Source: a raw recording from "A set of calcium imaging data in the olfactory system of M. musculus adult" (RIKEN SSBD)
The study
In vivo two-photon GCaMP imaging at several stages of the adult mouse olfactory system, comparing activity during nasal airflow (natural breathing, artificial sniffing or continuous flow) and during odors at several dilutions.

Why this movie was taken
It is one of many trials, not chosen for what it shows, and may be uneventful. A tracheotomized mouse gets artificial sniffing (one cycle per 0.6 s, inferred) and 12 s of 'Hex' (hexanoic acid or hexanal) at 1:100, name and dilution inferred from the file label. GCaMP3 reports calcium in mitral/tufted cells; that these are dendrites in glomeruli is inferred. Both panels show the same 306 x 24 µm strip, 0.66 µm per pixel. Top: gray fluorescence. Bottom: dF/F against the 48-53 s mean, blurred 4 µm: black no change, red +30%, yellow +80%, white +150% or more, blue -25%, cyan -50%. There are 288 frames, 0.097 s apart, each a mean of 3 scans, covering 48.0-75.9 s of an 81 s recording. Odor onset is not recorded; about 55 s is inferred from other trials of the series, so offset would be near 67 s. Detector offset, motion and bleaching are uncorrected; no breathing trace.

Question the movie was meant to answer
Does mitral/tufted cell calcium change around the odor period or with the sniff cycle, and if so where, when and in which direction?

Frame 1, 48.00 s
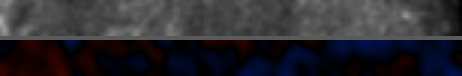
Mitral and tufted cells are the output neurons of the olfactory bulb, and GCaMP3 reports calcium in what are probably their apical dendritic tufts. Each tuft branches inside one glomerulus, where axons of sensory neurons sharing one odorant receptor release glutamate onto it. From other work, depolarization and back-propagating spikes open calcium channels in the tufts, while periglomerular and short-axon cells inhibit them, so odor can raise or lower calcium. Mouse glomeruli are roughly 50-100 µm across, so this 306 µm strip could cross several. The faint mottled texture, with brighter short processes at one end and a dark edge at the other, fits packed dendrites, but no glomerular border is certain.

Artificial sniffing pulls air through the nose every 0.6 s and can drive sensory neurons even without odor, partly through their mechanosensitivity. The trial asks whether hexanoic acid or hexanal, from about 55 s, adds excitation or suppression to that rhythm.

Now, before the inferred odor onset, the tufts are near rest: calcium deviates only weakly from the baseline mean, slightly up near the bright-process end and slightly down toward the other. These patches could be sniff-linked or spontaneous activity, but noise or slight motion would look the same, and one frame cannot show a rhythm.

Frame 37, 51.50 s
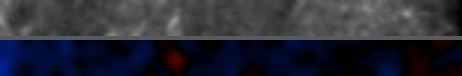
The tufts are in their pre-odor state, and their calcium already follows the artificial sniff weakly. In the neuropil beside the dark edge it crests near 49.3, 49.9, 50.5 and 51.0 s, about 0.6 s apart, swinging roughly 4% either side of baseline. The rest of the strip swings about half as much in the same rhythm. Airflow alone locks sensory neurons and mitral/tufted cells to the sniff in other work, partly through mechanosensation (PMC7378796), so this is probably rhythmic sensory drive without odor.

The swing steps up where the texture changes and fills an area about 90 µm wide, close to one glomerulus. Tufts there share sensory input and are electrically coupled in other work, so a glomerular border there is plausible. A movement in depth with each sniff could still contribute: the process at the field edge, outside that area, pulses by about 7% in step, although in-plane movement at this rhythm is far below a micrometre.

At 51.5 s the strip is just past the low phase of a sniff. A short process looks brighter and changes shape, so tissue motion probably explains that spot.

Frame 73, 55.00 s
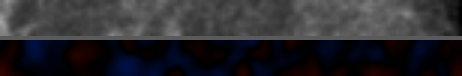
The tufts remain near rest up to the inferred odor onset, still pulsing weakly with the sniff. Calcium beside the dark edge crests near 51.8, 52.2, 53.0, 53.4, 54.1 and 54.6 s, each time about 3-6% above baseline, and dips slightly below it in between. The repeat at every sniff, strongest in the same territory, argues for steady airflow drive to dendrites that share one glomerular input rather than isolated spontaneous bursts. A small movement in depth with each sniff is not excluded.

The duller neuropil next to them behaves partly on its own. Its calcium reaches about 7-8% at 51.8 and 53.5 s, and at 53.5-53.6 s it stays up while its dark-edge neighbours are already falling. Those tufts probably fire a little spontaneously or catch some sniffs more strongly than others.

At the field edge the bright process brightens and dims with each sniff, so its low views are phases of a fast pulse, not one lasting dip. Tissue movement is likely to contribute there. At 55.0 s every group is at baseline, and no odor response is visible yet.

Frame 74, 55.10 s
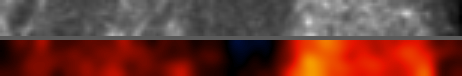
Tufts beside the dark edge have abruptly filled with calcium, the first strong event of the trial. In one 0.1 s step, GCaMP3 goes from baseline to about 30% above it across some 90 µm, and to about 50% nearest the duller gap, with bright spots standing out that are probably dendritic branches. This is the territory whose weak sniff rhythm was largest before. Its sharp limits on both sides, and the flat signal in the neighbouring gap, fit one glomerulus whose tufts share sensory input. They also argue against a brightness change or simple focus shift.

The rise is about ten times the earlier sniff swing and matches the inferred odor onset, so odor-laden air probably reached the receptors in this sniff. Sensory axons would then release glutamate, and the tufts would depolarize and spike together, opening calcium channels. A large spontaneous burst is not excluded until the rise persists or recurs.

Toward the bright-process end, calcium is up more weakly, by about 14%, perhaps in less sensitive or later-driven glomeruli, though out-of-focus light could contribute.

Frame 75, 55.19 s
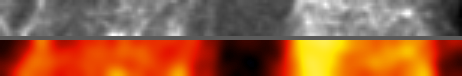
A second group of tufts has now joined the response. In this 0.1 s step, calcium across the territory toward the bright-process end climbs from about 14% to 40% above baseline over some 120 µm, and its fine dendritic branches brighten in place. This weakens the suggestion that out-of-focus light explained the first rise there. The region is wide enough to hold one large glomerulus or two.

The tufts beside the dark edge keep filling, to about 80-90% nearest the gap and 50-60% farther away. Individual tufts may fire unequally, or carry different amounts of indicator and resting calcium. The gap between the two groups, about 40-50 µm wide, is still near baseline at around 5%. It could hold few labelled dendrites, or tufts that respond weakly or later.

The staggered rise could reflect lower receptor affinity or slower sensory drive in the second group, but a weaker response would also become visible later. Part of the climb is probably GCaMP3 lagging behind the spikes.

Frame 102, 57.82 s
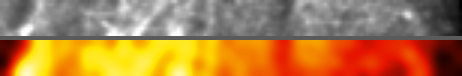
The response persists and breaks into pulses about every 0.6 s, which supports odor drive repeated at each artificial sniff over a single spontaneous burst. Calcium never empties between sniffs: GCaMP3 and clearance are too slow, so each pulse rides on a raised floor. The dark-edge tufts crest near the gap at about 105% in the first two sniffs, then at 91%, 76% and 61%, and their floor falls to about 35% by 57.4 s. Bright-process tufts instead keep cresting at 80-85% through 57.7 s after a smaller first pulse. Their sustained calcium argues against odor loss or bleaching; adaptation of the dark-edge sensory axons or local inhibition could explain the decline.

The gap contains responsive dendrites too. Its calcium rises after 55.2 s, to about 30% and then 44% by 56.1 s, falls to 17% at 56.9 s and reaches 53% at 57.8 s. It climbs while the dark-edge tufts are already falling, by roughly 0.1-0.2 s, so these dendrites probably belong to another glomerulus that responds later in each sniff.

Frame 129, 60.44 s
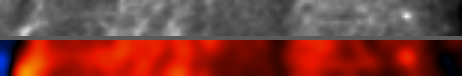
All three groups of tufts still respond at every sniff, and each keeps its own place in the cycle. The dark-edge tufts crest first, near 58.3, 58.9, 59.5 and 60.1 s. Bright-process tufts follow by slightly less than 0.1 s, and the gap usually crests last, at 58.40 s for example. The troughs are staggered too: after the 58.3 s pulse the dark-edge tufts bottom at 58.60 s, bright-process tufts at about 58.7 s and the gap at 58.79 s. A focus or brightness change would move all three together, so this supports separate glomeruli driven at different delays.

A slower change overlies the pulses. The gap makes its largest response, about 61%, at 58.40 s, then crests at only 25-30% by 59.6-60.2 s. Dark-edge crests go from 64% to 52-58%, and bright-process crests from 68% to 52%. Uniform bleaching could not do this. In other work glutamate drive to these dendrites adapts or facilitates across sniffs differently in each glomerulus (PMC8059884); local inhibition is also possible. The below-baseline signal beyond the edge process is probably tissue drift.

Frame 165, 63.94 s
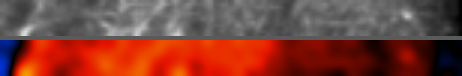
The gap tufts regain part of their response while their neighbours weaken slowly. Gap crests climb from 26-30% above baseline near 61 s to about 40% at 62.6-63.9 s, below the 61% of 58.4 s. Dark-edge crests slip from about 51% to 40-43% and bright-process crests from 58% to about 50%. The border between gap and dark edge stays sharp, and a focus or brightness shift would hardly drive neighbours apart this way, so they are probably separate glomeruli.

The gap's gain therefore rises and falls over several sniffs while odor and airflow continue, unlike the steadier decline next door. Changing sensory drive, or inhibition that waxes and wanes on that glomerulus, could do this; calcium alone cannot tell them apart. The slow decline of the flanking groups fits receptor adaptation or growing inhibition.

At 63.94 s the gap is still at about 30%, just past its crest, while the dark-edge tufts are in their trough at 10-15%. That contrast belongs to their different sniff phases. Odor drive clearly continues in all three groups.

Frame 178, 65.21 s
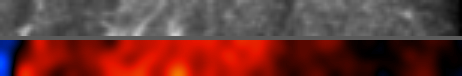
Within single sniffs, the staggered responses show directly. At 64.14 s the dark-edge tufts nearest the gap jump from about 14% to 30% above baseline while gap calcium sinks to its trough, near 19%. By 64.33 s the gap has refilled to almost 40% and the bright-process tufts peak near 48%. At 64.43 s the gap crests at about 47% while the dark-edge tufts are already sinking. The next cycle largely repeats this: dark-edge tufts are high again at 64.82 s, bright-process tufts peak at 64.91 s and the gap holds its crest to 65.01 s. All three groups fall by 65.21 s, to about 10% at the dark edge and 24% elsewhere.

Such opposite changes across a sharp border strongly support separate glomeruli responding at different sniff phases. The delay could come from weaker or slower receptor drive, or from early inhibition by periglomerular cells; calcium alone cannot separate these. In other work the sensory glutamate signal itself arrives at different latencies in different glomeruli (PMC8059884), which favours the first.

The shared fall at 65.21 s is probably a sniff trough, not odor offset.

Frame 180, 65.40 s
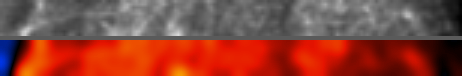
The shared fall at 65.21 s was a sniff trough: the tufts have already begun another response, so odor is probably still reaching the receptors. The dark-edge tufts nearest the gap lead again. In 0.1 s they double from about 10% to 20% above baseline while the gap sinks from 24% to 19%, and by 65.40 s they reach roughly 30%. Only then does the gap refill, to about 28%, as the bright-process tufts climb broadly to 35%. The same order has held at each of the last sniffs, and the opposite first step argues against a shared focus shift.

The dark-edge territory fills unevenly: a zone about 35 µm wide beside the gap rises strongly, a patch near the far edge modestly, to nearly 20%, and the neuropil between them to about 15%. Yet these parts rise and fall together, so unequal drive, inhibition or labelling within one glomerulus is more likely than two glomeruli.

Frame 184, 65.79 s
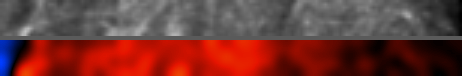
The tufts finish the sniff response that began after 65.21 s. The gap responds late but strongly: its calcium jumps from about 28% to nearly 50% above baseline by 65.50 s and holds there at 65.60 s, when the dark-edge tufts are already sinking from 36%. This is about twice its weakest response near 61.4 s, so its gain still varies from sniff to sniff. Bright-process tufts crest around 65.50-65.60 s at roughly 40%. By 65.79 s the gap is at about 27%, the dark-edge tufts at 5-17% and the bright-process tufts at 24%, nearing another trough about 0.6 s after the last, as expected for one sniff.

The gap's responding area is about 45-50 µm wide, which suits a small glomerulus, and a narrow, weaker strip borders it on the dark-edge side.

The shared fall probably reflects fading sensory input and calcium clearance between sniffs, perhaps helped by inhibition. Slight motion may add to it, but cannot easily explain the staggered peaks.

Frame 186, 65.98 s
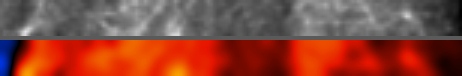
The next sniff has begun to drive the tufts on both sides of the gap, while the gap itself is still emptying. Near the dark edge, tufts beside the gap rise from about 16% above baseline to 22%, then 37%, and the separate far patch brightens with them. Bright-process tufts stay near 25% at 65.89 s, then jump to roughly 38% along their whole territory. Over the same 0.2 s, gap calcium falls from about 27% to 19% and then 16%.

A low flanked by two rises cannot come from a shared brightness change, so the gap probably is a separate glomerulus between two earlier-responding groups. Late sensory drive alone could explain a later trough there, with calcium clearing from the previous sniff; inhibition from the active neighbours is possible but not shown.

At nearly this phase, 65.40 s, the gap had already refilled to 28%, so its response is now later or weaker, although the steep rise makes small timing shifts matter.

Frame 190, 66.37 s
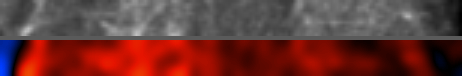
The gap glomerulus almost misses this sniff while its neighbours respond normally. Bright-process tufts climb to about 43% above baseline at 66.08-66.18 s, slightly more than in the previous sniff, and dark-edge tufts beside the gap peak near 39%. Gap calcium instead sinks to about 12% and stays at 12-14% through 66.37 s, although its previous crest was near 50% at 65.5-65.6 s and another was due near 66.2 s.

Because the neighbours respond, neither lost airflow nor bleaching explains this. The gap had already faded from 61% to about 25% around 59.6 s and recovered, all during odor, so another swing of its own gain, by weaker sensory release or local inhibition, is a simple explanation, though this low is deeper. Thinning odor that falls below its threshold first is also possible; the exact offset time is unknown.

By 66.37 s the flanking groups have fallen to about 24% and 10-18%, a shared trough roughly 0.6 s after the last, so it does not itself show odor offset.

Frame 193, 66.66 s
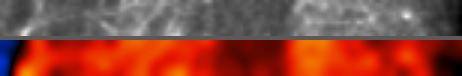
The tufts on both sides of the gap respond again, about one sniff after their last response, so odor is still driving them at 66.66 s. Tufts beside the gap on the dark-edge side lead: calcium edges up to 22% above baseline at 66.47 s while bright-process tufts are still dipping, then passes 35% and reaches about 45%. Bright-process tufts follow by about 0.1 s and are at 34%, still rising.

The dark-edge crest exceeds the previous sniff's 39%, which speaks against a simple loss of odor. The neuropil between its two active patches fills with them, to nearly 30%, which favours one unevenly driven glomerulus over two, though it does not settle it.

The gap glomerulus instead drains to about 7% at 66.57 s, then lifts to about 14%. That flicker may begin its own late response or be blurred neighbour signal. Selective adaptation, weaker sensory drive or inhibition in the gap is likelier than fading odor, but its usual late crest is not yet due.

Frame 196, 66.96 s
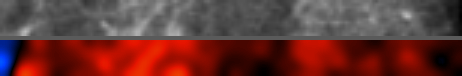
The gap glomerulus has now responded only weakly in a second sniff. Its late crest was due near 66.8 s, yet calcium there peaks at about 15% above baseline at 66.76 s, then drops to about 7%. A small late response may remain, but blurred neighbour signal could produce as much. Both neighbours have just responded, so a selective change in the gap is still favoured, although odor falling below its threshold first is not excluded. The neighbours themselves diverge: the dark-edge crest grew from 39% to 45% while the bright-process crest fell from 43% to 36%.

The flanking tufts finish in the order they began. Calcium beside the gap on the dark-edge side is already falling at 66.76 s, while bright-process tufts are only then at their crest. By 66.96 s both are near 20-23%, a trough about 0.6 s after the last. The weaker neuropil between the dark-edge patches empties furthest, to about 10%.

This shared fall is expected between sniffs, so only the next one can show whether odor has ended.

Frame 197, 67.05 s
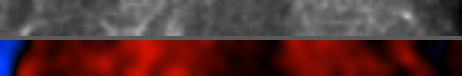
The tufts are still in the trough between sniffs, and no new response has begun. Bright-process tufts lose more calcium, from about 23% to 16% above baseline, as GCaMP3 decays and probably little new spiking replaces what is cleared. The gap glomerulus stays close to rest, at about 4%.

The dark-edge tufts are also falling or flat. Calcium beside the gap slips from about 20% to 16%, the far patch from 15% to 10%, and the neuropil between them holds near 10%. At nearly the same phase one sniff ago (66.47 s) the tufts beside the gap had already turned upward, to 22%, so their usual early rise is late or smaller this time. The timing of one 0.1 s frame is too coarse to be sure.

The inferred odor offset is near, but this trough alone fits either ongoing odor or its end.

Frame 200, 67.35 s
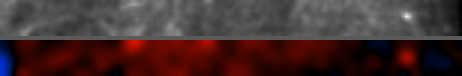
The tufts on both sides of the gap fail to make the odor response due in this sniff, the first time they miss together. Their last crests were near 66.7 s, so the next should come at about 67.2-67.3 s. Beside the gap on the dark-edge side, calcium makes only a small lift, from about 16% to 20% above baseline at 67.15 s, then sinks to about 6%. Bright-process tufts just drain to about 10%.

This fits odor ending. The dark-edge tufts have given twenty crests since 55.1 s, which at 0.6 s each fill the stated 12 s exposure. Sensory axons now probably release too little glutamate for a strong response, while residual calcium is cleared. The brief lift is about the size of the weak sniff pulses seen before odor, so airflow alone, or a last trace of odor, could produce it. A skipped sniff or inhibition could also explain one miss.

The gap drifts up slightly, from 4% to 9%, which erases its border with the draining neighbours. So small a rise could be a weak late response or motion.

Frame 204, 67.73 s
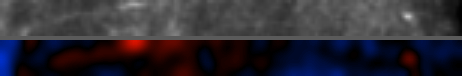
The tufts have drained back to about their pre-odor calcium, so odor drive has very probably ended. Dark-edge tufts fall first, from about 5% above baseline to just below it by 67.54 s and about 5% below by 67.64-67.73 s. Their next early rise should already be visible, so they miss a second sniff in a row, and even the weak sniff swing of the pre-odor period is not seen in them. The gap sinks from about 9% to near zero. Bright-process tufts empty to about 3%, and their next crest is not quite due.

Without new spiking, pumps and exchangers probably clear the remaining calcium while GCaMP3 releases what it bound. The dark-edge undershoot could reflect post-odor inhibition or less spontaneous and airflow-driven firing, but bleaching or a focus shift would also lower the signal. Two small bright structures, one in each flanking territory, stay 10-20% above baseline as the surrounding neuropil empties. Slow calcium clearance in single dendrites is likely, although the strip has also shifted by a fraction of a micrometre.

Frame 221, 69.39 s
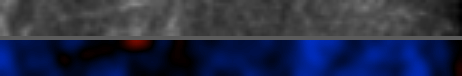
The dark-edge tufts have settled into a sustained low after the odor. Calcium there deepens from about 6% to 10-13% below baseline by 68.3-68.6 s and stays down through 69.39 s. Their weak pre-odor sniff swing, about 4% either side, has gone almost flat, although bright-process tufts still swing by about 2% and the field edge by more. Airflow therefore probably continues, and these tufts have stopped following it. The low fades across the gap border, where the gap slides only to about 5% below baseline and bright-process tufts stay within a few percent of it. Uniform bleaching or tissue motion would not silence one territory, so reduced firing is probable, through adapted sensory axons or lingering inhibition.

The dark-edge bright spot fades in place over about a second, so slow local calcium clearance is its likeliest cause. The short bright process also fades, from about 20% to 8% above baseline. Slow clearance in one dendrite fits that too, as the same process lingers and fades in repeat trials, one of them nearly still.

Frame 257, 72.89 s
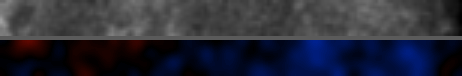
The dark-edge tufts stay below their pre-odor calcium more than 5 s after the inferred odor offset, though the low is easing. At 69.4-71.1 s they sit roughly 9-13% below baseline, and by 72.3-72.9 s about 5-9%, with the neuropil between the two active patches nearest to rest. Their small sniff pulses start to come back as well, at about 1-2% either side, less than half the pre-odor size. A low level and a weak rhythm recovering together suggest that these tufts are regaining airflow-driven firing.

The deepest lows lie beside the gap and in the far patch, the zones the odor drove hardest. That match favours reduced firing in the same dendrites, through adapted sensory axons or lingering inhibition, over general bleaching. In other work lowered mitral/tufted calcium usually goes with lowered glutamate input (PMC8059884), which points to the sensory axons, but neither is measured here.

Gap calcium stays about 3-5% below baseline. Bright-process tufts are back at baseline and keep a swing of about 2% with each sniff. The short process is close to rest, with only slight flickers.

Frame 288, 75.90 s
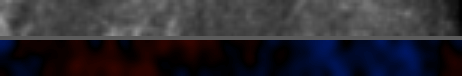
The dark-edge tufts end the movie slightly below their pre-odor calcium, almost 9 s after the inferred odor offset, but they again follow the sniff. Their calcium averages about 5-6% below baseline after 73 s, half the depth of the low at 68-72 s. It swings between about 1-4% below on crests, such as 73.96 and 75.12 s, and about 9% below in troughs, such as 74.83 and 75.41 s. That is over half the pre-odor swing, at the same 0.6 s period, so the fluctuation is largely rhythm rather than noise. Airflow-driven firing has probably returned in part, as sensory axons recover from adaptation or inhibition wears off. Sniff-linked motion may add to it.

No glomerulus shows another odor-sized response. Bright-process tufts swing gently about baseline with each sniff. The gap makes a small rise, to about 6% at 75.22 s, like its weak pre-odor events, and ends near rest. With those two groups back at baseline, bleaching of the whole strip can explain little of the dark-edge low; slow local drift is less likely but not excluded.

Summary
Mitral and tufted cells probably receive odor input through dendritic tufts in glomeruli; glutamate from sensory axons depolarizes them, and calcium enters. At 48-55 s the tufts stayed near rest but pulsed weakly every 0.6 s, by about 4% either side of baseline in the dark-edge tufts and 2% elsewhere, probably driven in part by airflow. At 55.10 s, the inferred odor onset, dark-edge tufts filled abruptly; bright-process tufts followed within 0.1 s, and the gap between them rose at 55.2-56.1 s. Twenty pulses followed, one per 0.6 s, filling the 12 s exposure. Dark-edge tufts reached about 105% above baseline and declined to about 40%; bright-process tufts held 80-85% until 57.7 s, then declined to about the same. Within each sniff, bright-process tufts crested about 0.07 s after the dark-edge tufts and the gap usually about 0.17 s after. The gap's response rose and fell on its own: 61% at 58.4 s, about 25% near 59.6 s, 50% at 65.5 s, and about 15% in the last two sniffs. After the crest near 66.7 s the odor pulses stopped, and calcium reached baseline by about 67.6 s. Dark-edge tufts then sat 9-13% below baseline with almost no sniff pulse, and both level and rhythm partly recovered by 76 s; bright-process tufts and the gap ended near rest.

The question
Yes to both parts, for three territories. Calcium rises from 55.10 s until about 67 s, most in the dark-edge and bright-process tufts and later in each sniff in the gap. It follows a 0.6 s cycle before, during and after odor; the odor pulses are three to six times larger than the pre-odor ones. The order across territories repeats in three other trials of the same field. After odor, calcium falls below baseline mainly in the dark-edge territory and its sniff pulse disappears for about 2-3 s, while bright-process tufts keep pulsing. That local loss makes real suppression likelier than drift or bleaching, and the low also recurs in the repeats. Without a breathing trace, true sniff phase is unproven; depth movement may add to the weak rhythm, and without a blank trial odor cannot be fully separated from a coincident airflow change.

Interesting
1. Three neighbouring territories keep fixed places in the sniff: dark edge, then bright process about 0.07 s later, then gap about 0.17 s later, with nearly the same lags in the repeats. Slower or weaker sensory drive is likely, since sensory glutamate itself arrives at different latencies in different glomeruli (PMC8059884); early inhibition is the alternative. I am confident of the lag, less of its cause. Test: image glutamate and calcium together, vary concentration, and block inhibition.

2. The gap's gain changes several-fold between sniffs while its neighbours respond steadily, and its weak spells fall at different times in each repeat. That argues against thinning odor as the reason for its late dropout. Fluctuating inhibition, unsteady sensory release near threshold, or spontaneous state could do it. Confidence is moderate. Test: image sensory-axon release in the gap over longer odor pulses and look for the same fluctuations.

3. After odor the dark-edge tufts lose both calcium and their weak airflow rhythm, then regain them together over several seconds. Adapted sensory axons that no longer follow airflow, or lingering inhibition, would explain this. I am fairly confident of the loss, less of the mechanism. Test: add a calcium-insensitive label and a blank trial, stop airflow before odor to see whether baseline falls by the same amount, and block GABA receptors.

